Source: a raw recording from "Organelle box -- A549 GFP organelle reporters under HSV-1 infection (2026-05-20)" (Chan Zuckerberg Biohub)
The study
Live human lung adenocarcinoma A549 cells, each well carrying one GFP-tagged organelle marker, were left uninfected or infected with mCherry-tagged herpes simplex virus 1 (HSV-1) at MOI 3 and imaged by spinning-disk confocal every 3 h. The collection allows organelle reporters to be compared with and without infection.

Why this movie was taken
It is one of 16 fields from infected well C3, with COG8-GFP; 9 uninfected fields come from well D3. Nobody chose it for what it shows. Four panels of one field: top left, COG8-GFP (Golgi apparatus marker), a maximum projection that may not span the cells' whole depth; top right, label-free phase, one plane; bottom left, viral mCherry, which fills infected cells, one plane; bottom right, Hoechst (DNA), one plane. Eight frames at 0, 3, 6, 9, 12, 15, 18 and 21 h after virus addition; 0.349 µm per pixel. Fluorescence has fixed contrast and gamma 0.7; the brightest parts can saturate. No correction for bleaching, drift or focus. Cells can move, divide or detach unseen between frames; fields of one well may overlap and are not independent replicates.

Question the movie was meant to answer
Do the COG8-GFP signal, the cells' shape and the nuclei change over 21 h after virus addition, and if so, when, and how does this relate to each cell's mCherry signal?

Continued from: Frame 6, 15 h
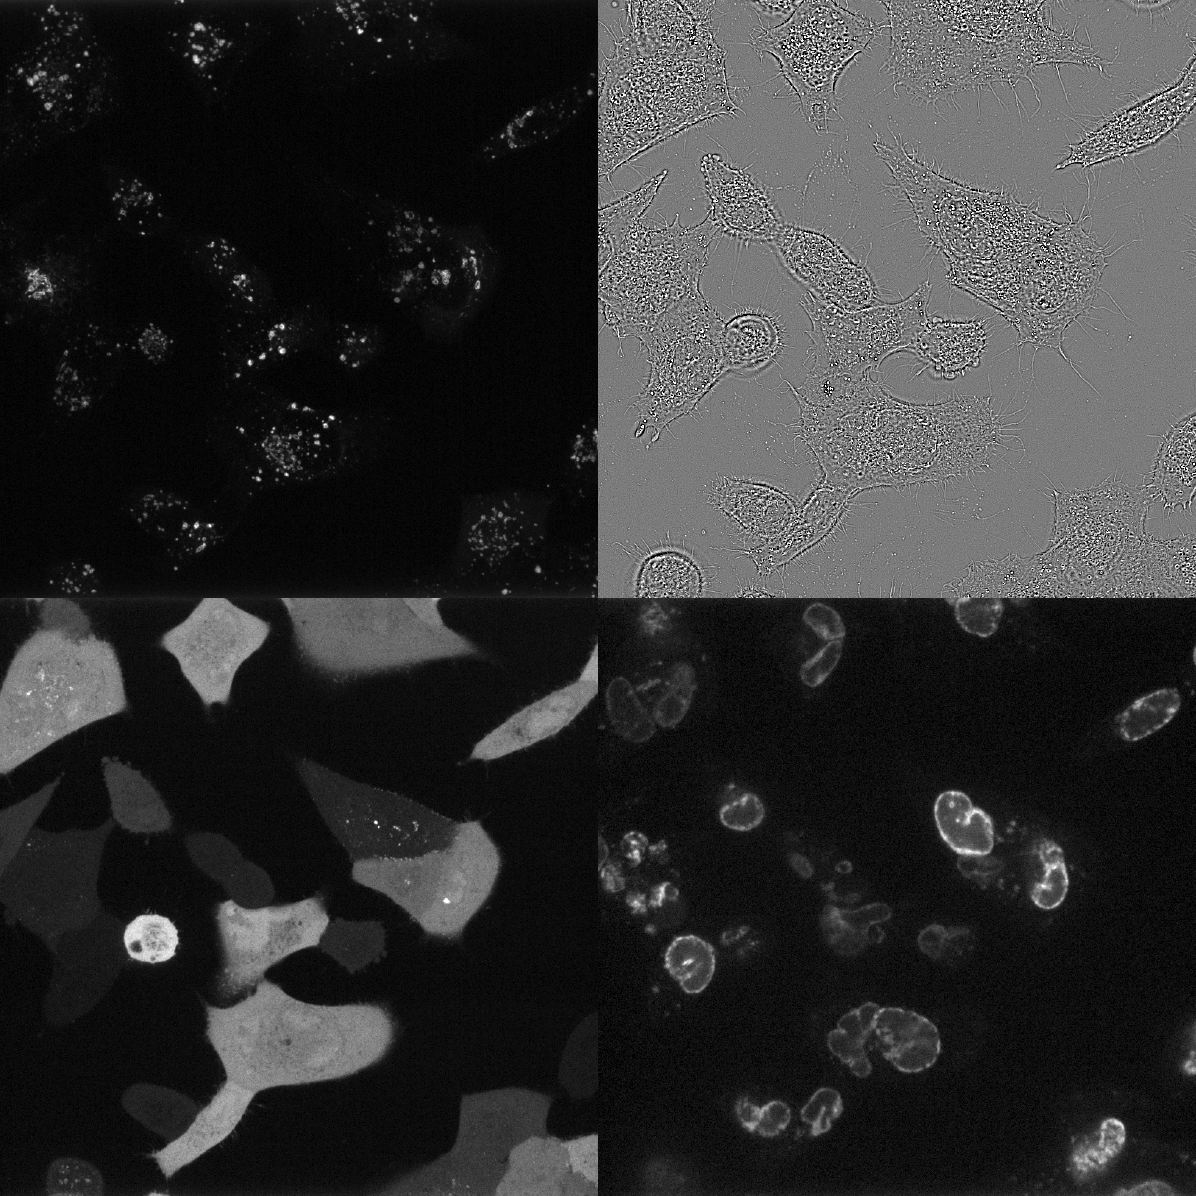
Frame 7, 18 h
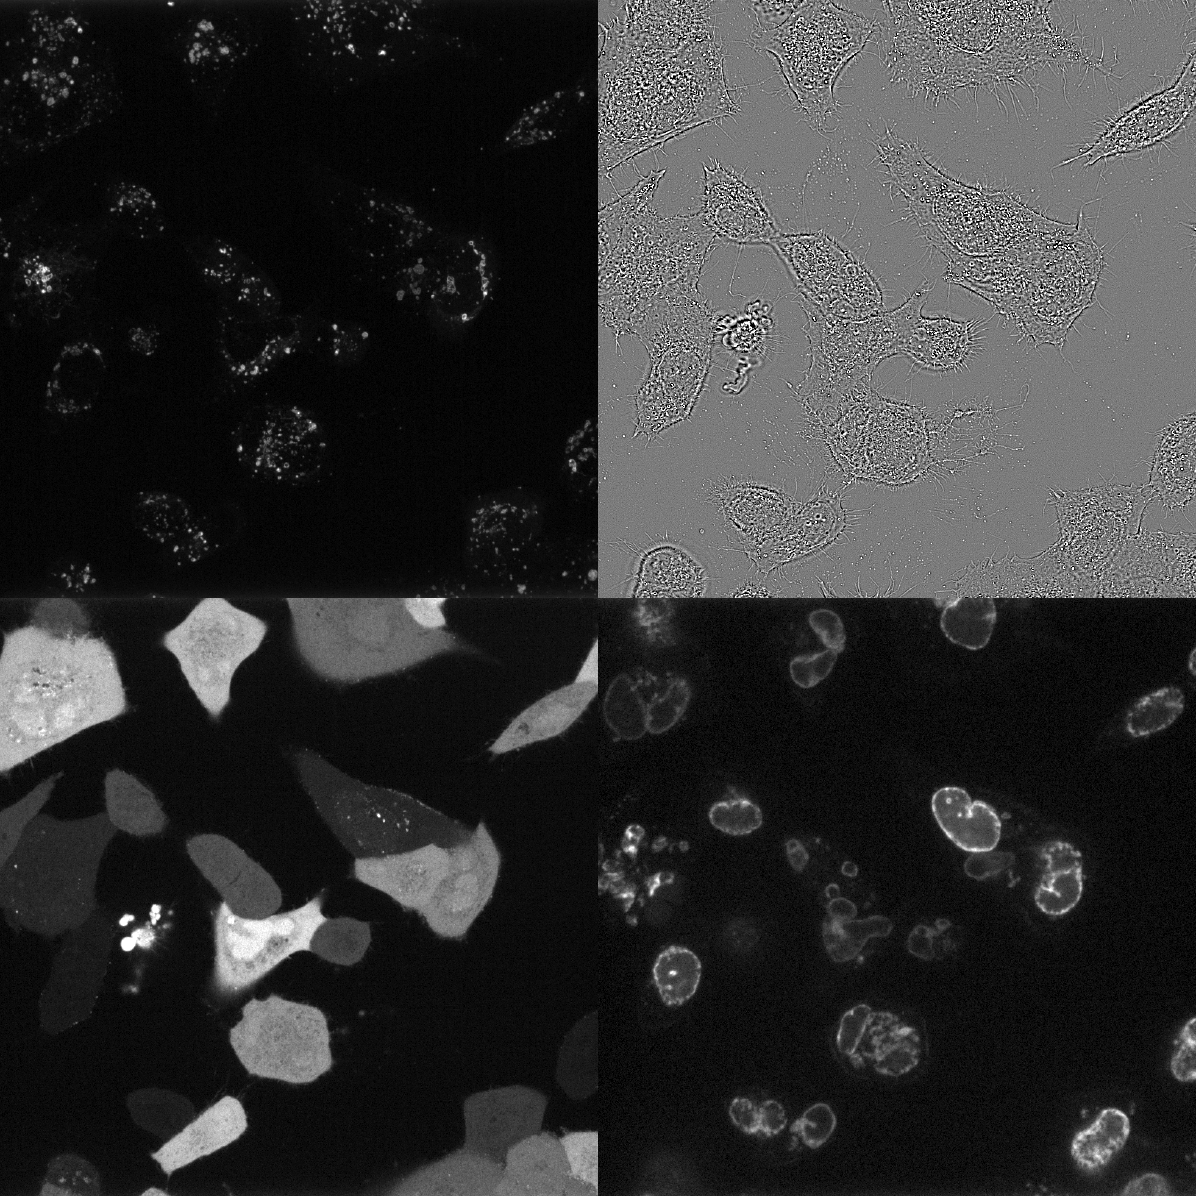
Late infection now kills a cell in view and pulls others off the substrate. The rounded left cell, intact at 15 h, has broken up into intensely mCherry-bright blebs and debris, fulfilling the injury suspected at 12 h; apoptosis-like fragmentation is likely, but shape alone cannot separate it from other death. The lower-central cell withdraws its broad margin, leaving retraction fibres and parting from its lower-left neighbour, and its two nuclei are squeezed together, one crumpled. Weakened adhesion plus actomyosin tension would do this.

In the central polygonal cell mCherry brightens again, and the nuclear excess seen at 15 h grows clearer in its lobes; nuclei in the crescent and upper-left cells show this more weakly. The 12 h oval may therefore have been general nuclear accumulation rather than a replication compartment.

The crescent cell's lower neighbour has overtaken it and is now about a quarter brighter across a visible boundary, so their cytoplasms remain separate and its rise was its own expression; the upper boundary also persists. A short dark line inside the elongated pair may be a membrane between the two bodies.

COG8-GFP remains largely dispersed, often in arcs around nuclei, including in a very weakly positive left cell, while the left-edge cell keeps its cluster.

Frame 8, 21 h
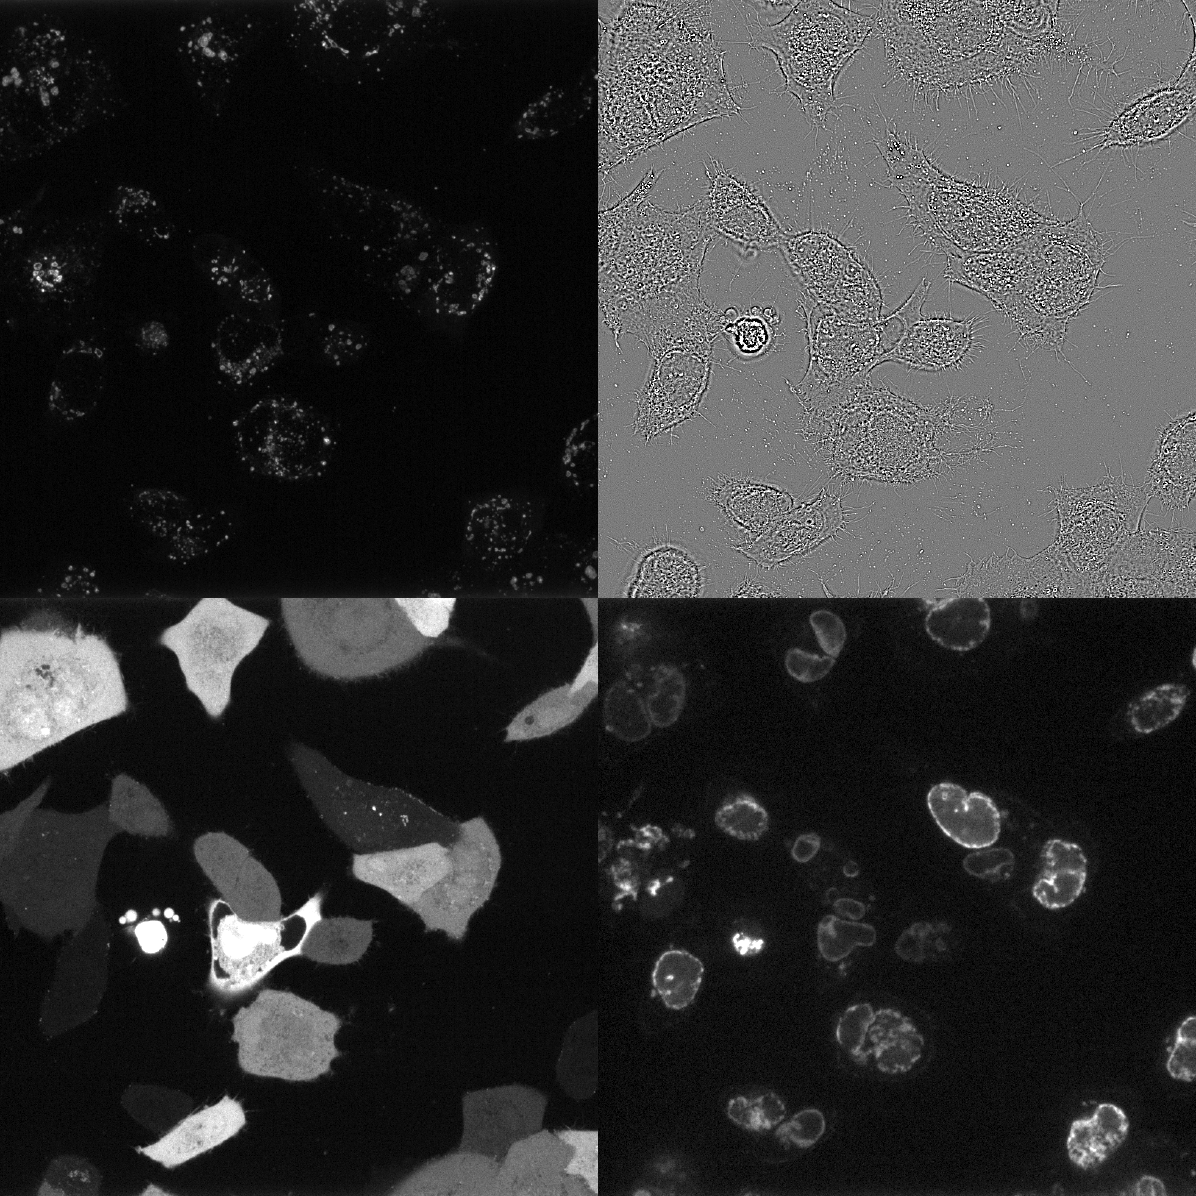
HSV-1 infection has now pushed the central polygonal cell into severe injury. Its mCherry rises again, close to the recording limit, and large clear spaces split its granular, perinuclear cytoplasm from a thin mCherry-rich rim. These are probably giant vacuoles or collapse of the cell interior away from its margin; membrane integrity cannot be read here. Its Golgi puncta, an arc at 18 h, now ring the nucleus.

The dying left cell has become a mCherry-filled sphere with small vesicles and compact, Hoechst-bright DNA, supporting apoptosis-like condensation. It still holds its mCherry, so the main body has probably not ruptured.

The crescent cell's lower neighbour keeps rising while the crescent cell itself stays level, and is now about half brighter across a sharp boundary: neighbouring cells run separate infections at their own pace. A seam and notch between the two bodies of the elongated pair argue for two compartments, although their mCherry is still equal.

The lower-central cell respreads a little, by roughly 15% in area, its two nuclei still together. Elsewhere Golgi dispersal persists, even at low mCherry; the weakly positive left-edge cell still keeps its cluster. Reporter level therefore predicts Golgi state only loosely.

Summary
COG complexes tether vesicles that recycle Golgi enzymes, and microtubules usually hold the stacks beside the nucleus. HSV-1 replicates in the nucleus and draws on Golgi-derived membranes for its glycoproteins and envelope. At 0 h, most cells were flat, with compact juxtanuclear COG8-GFP and mostly smooth nuclei, although a central group was already lobed. By 3 h, some cells had retracted and their Golgi had tightened, before mCherry was visible. By 6 h, retraction was widespread, four cells clearly expressed mCherry, and several Golgi had broken into puncta. From 9 to 12 h, mCherry spread through most of the field and chromatin formed rims around dark nuclear interiors, consistent with replication compartments displacing host DNA. By 15 h, most remaining clusters had scattered. From 18 to 21 h, puncta often ringed nuclei, one cell condensed and blebbed, and another developed large clear spaces. Other cells respread, mCherry levels stayed very unequal, and the cell population did not grow.

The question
Largely answered: all three features change, and three uninfected fields do not show these changes. Bare substrate rises from about 12% at 0 h to 31% at 6 h and a peak near 41% at 9 h, then falls as cells respread; uninfected sheets close their gaps by 6 to 9 h. The share of COG8-GFP area held in large bodies falls from about 0.9 at 0 to 6 h to 0.5 at 9 h and 0.2 at 15 h, but stays at 0.75 to 0.95 without virus; two other infected fields follow the same course. Indented nuclei appear from 3 h and rim-bound chromatin clearly by 9 to 12 h. Uninfected nuclei rise from about 22–30 to 50 per field, with mitoses, whereas the infected field goes from about 25 to 21 with no mitotic figure at the sampled times.

Across the field, Golgi dispersal accompanies the rise of mCherry, but reporter level predicts it poorly in single cells: some Golgi scatter before mCherry is clear (6 h), a bright crescent cell stays clustered through 12 h, and a weakly positive left-edge cell, scattered at 6 to 9 h, regathers its Golgi by 15 h and keeps it. Retraction precedes visible mCherry. The controls come from one other well, so a handling difference is not excluded, and three-hour gaps limit ordering. COG8-GFP per nucleus also dims without virus, so dimming alone is not evidence of COG8 loss.

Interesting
1. Weak mCherry can accompany advanced nuclear change. A lower-left cell and the crescent cell's upper neighbour have marked chromatin rims at 12–21 h despite low mCherry. Reporter output may be uncoupled from viral DNA replication, or the reporter may be lost from some genomes. The mismatch is clear, its cause is not. Stain ICP8 and a late protein, and label viral DNA, in the same cells.

2. Fusion appears selective and early. The lower-central pair and a top pair, each one positive and one negative cell at 6 h, probably merged by 9 h with mCherry level throughout. Both boundaries of the crescent cell persist instead; its lower neighbour merely passed through the same mCherry level. Local glycoprotein exposure or membrane contact could decide this. Moderate confidence; test by mixing differently labelled cells, photobleaching across boundaries, and gB- or gH-null virus.

3. Two cells may have attempted division while infected. The left-edge cell rounded up, then flattened by 12 h with many DNA clumps; one cell above the centre became two bodies with unequal DNA. ICP0 destabilizes centromeres, stalls cells early in mitosis and can cause division without chromosome segregation (PMC3447814). This is a guess, since no mitotic figure was caught and DNA fragmentation is an alternative. Image a kinetochore and tubulin marker every few minutes.

4. Early retraction is partly reversible: left cells rounded by 6 h have respread by 12 h. This could be transient stress or a temporary viral effect on adhesion. The shape change is clear, the cause uncertain. Compare mock and UV-inactivated virus with frequent imaging, then inhibit ROCK.

